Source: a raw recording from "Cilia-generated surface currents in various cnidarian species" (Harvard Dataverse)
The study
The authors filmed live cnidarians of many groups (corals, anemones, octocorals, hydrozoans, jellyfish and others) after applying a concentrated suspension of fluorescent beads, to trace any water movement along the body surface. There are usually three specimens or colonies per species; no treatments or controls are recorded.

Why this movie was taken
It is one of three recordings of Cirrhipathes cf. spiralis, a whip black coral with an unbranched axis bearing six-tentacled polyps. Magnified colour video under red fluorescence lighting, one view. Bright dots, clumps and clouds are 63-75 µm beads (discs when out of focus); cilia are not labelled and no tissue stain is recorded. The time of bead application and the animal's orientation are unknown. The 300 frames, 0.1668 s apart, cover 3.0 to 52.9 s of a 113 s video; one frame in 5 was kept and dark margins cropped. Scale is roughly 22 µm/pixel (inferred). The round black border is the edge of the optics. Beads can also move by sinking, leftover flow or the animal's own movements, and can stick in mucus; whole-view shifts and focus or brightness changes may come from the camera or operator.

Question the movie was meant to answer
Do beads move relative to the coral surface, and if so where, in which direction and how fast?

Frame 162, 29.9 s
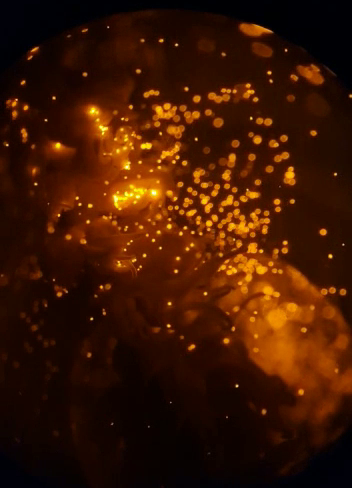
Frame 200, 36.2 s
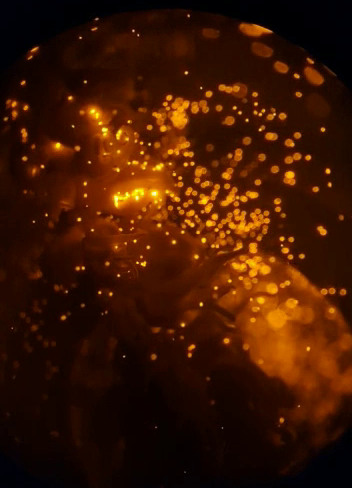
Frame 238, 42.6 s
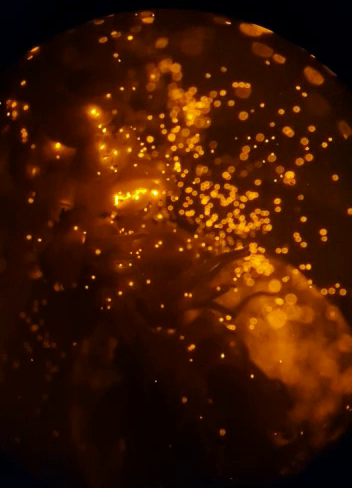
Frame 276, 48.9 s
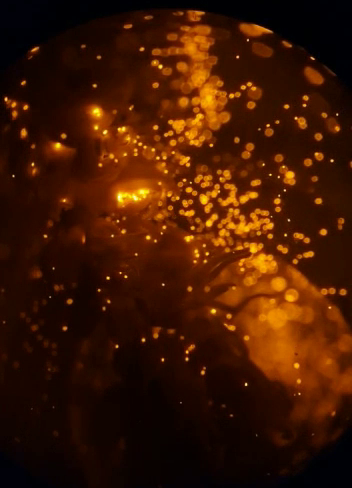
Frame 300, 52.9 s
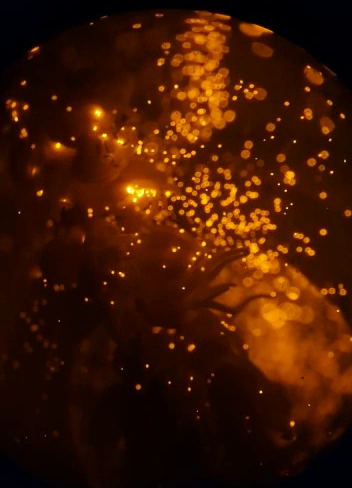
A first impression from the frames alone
One lobe brings beads in at its tip while shedding others from its base. Seen: beads climb and spiral at the ring at about 0.1 mm/s while other beads slide off the base of the same lobe and join the outward stream at a similar speed. Inference: neighbouring tracts on one polyp may beat in different directions, or lie on either side of a dividing line, so that a bead's landing place decides whether it is taken in or cleared. A single residual flow would not readily give both routes on nearly still tissue. The beads are nominally alike, so sorting by position is more likely than sorting by particle quality.

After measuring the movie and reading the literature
One coral lobe draws in and sheds beads
On one polyp of one whip black coral, beads on the left of a small cone circled into what looks like the mouth while beads on its right flank moved away, and in the 61 of 101 bead tracks whose outcome was clear (25 in, 36 out) the two groups started on different sides.

First, what is missing: cilia were not imaged or blocked, beads were not seen to land, and the full pattern was not found in either of the other two colonies (0 of 2). What follows describes one polyp.

A whip black coral polyp must take in food and keep itself clean with the same skin. Here one raised lobe seems to do both. The ring at its tip is a rounded rim about 0.4 mm across with a dark slit inside, most simply the mouth on its oral cone (inference). Beads climb the left of the lobe at roughly 0.15 mm/s and circle the ring at about 0.08 mm/s in one direction, up to one and a half turns. Of six late tracks ending near its centre, four fade out. That looks like swallowing, but a bead hidden behind a lip would look the same in a single view.

On the right flank beads move away, 36 of 42 tracks over four time windows. So both routes exist. Some of the stream at the base was never on the lobe, though: it arrives from the lower left and runs past along the groove.

Of 101 tracks crossing the lobe, 61 had a clear fate, 25 in and 36 out; first tracked position predicted it in 98%, and a line fitted on early tracks classified all 24 late ones. This flatters the claim: 'out' was defined by ending on the right, some tracks began in the outgoing stream, broken tracks may count a bead twice, and 38 fates are unknown. Other measurements cut against a tidy divide. The left side was three in and three out in one window, two beads touched the ring and left, and a quarter of tracks near the ring centre moved outward (11 of 45).

Leftover flow and tissue motion are poor explanations, because free beads mostly travel down the image and the tissue is nearly still late on. Taking every fifth frame should not create the routes, as beads move only about a pixel per kept frame, and no averaging entered the tracks. Projection could help to produce the divide: equal sharpness excludes only large depth differences. Opposed ciliary beating, one stream splitting around a cone, and suction by the mouth all remain possible.

The idea is in print. The source paper, PMC13111671, reports Cirrhipathes currents branching to mouths and tentacles, and transport toward and away from the mouth on one disc in other hexacorals. PMC13319206 describes flow up to the mouth and out toward the tentacles, mouth vortices and ingestion in related black corals. Left as new is a bead-by-bead map of both routes on one Cirrhipathes cone: a single example of a known kind.

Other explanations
Probabilities overlap, since several could act together.
1) One upward ciliary stream split by the cone's shape, no opposed beating. FOR: cleft stream arrives from lower left and passes by. AGAINST: right-rim beads move directly away from the ring. About 0.35, not excluded.
2) Mouth suction or pharyngeal cilia added to a general outward surface flow. FOR: weak inward motion in the ring only. AGAINST: approach tract begins 25-35 px from the ring and is the fastest. About 0.2.
3) Projection: right-flank beads on mucus or an edge behind the cone, or ring beads occluded by a lip. FOR: single view; chain of beads at the right margin in frames 250-290. AGAINST: similar focus, a weak test. About 0.2.
4) Residual flow or sinking. AGAINST: free beads mostly go down the image while surface beads climb and circle. About 0.03.
5) Tissue rotation or contraction. AGAINST: beads orbit inside an unmoving rim. About 0.02.
6) Sorting by bead quality: untested.

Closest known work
Nearest: PMC13111671 (opened, passages; source paper). Same: species, beads, currents branching to mouth and tentacles; toward/away domains on one disc in other hexacorals; FTLE barriers. Left as new: both routes mapped bead by bead on one Cirrhipathes cone, with inward circling.
PMC13319206 (opened, passages; Stichopathes sp. and Antipathella wollastoni). Same: beating epidermal cilia; flow 'moves up towards the mouth opening and then extends laterally towards the tentacles'; 0.25 mm vortices at the open mouth; ingestion of microalgae; occasional ejection. Differs: other species, small tracers, no bead fate against position.
PMC7200650 (not opened, abstract only): ciliary vortices over Porites.
Yonge; Lewis and Price, as cited in PMC13111671 (not opened): flows toward and away from the mouth in many corals.

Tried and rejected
Residual flow or sinking, drift, tissue rotation and repeated frames were tested and did not explain the routes; the depth test is weak. A suspected second, ejecting mouth at (107,156) was rejected: beads arrive from above at (103,153) and from below at (109,158) and leave at (110,154), so two feeder paths seem to meet at a fold where tracks break. Radial counts around guessed mouths in the other movies found no clear inward sink; the same count in the main movie gives 23 in and 11 out at r 3-14, so it can detect one. Further searches found nothing closer. Needed and not done: cilia imaging, ciliary block, single-bead placement, side view, a divide test restricted beforehand to beads first seen upstream.

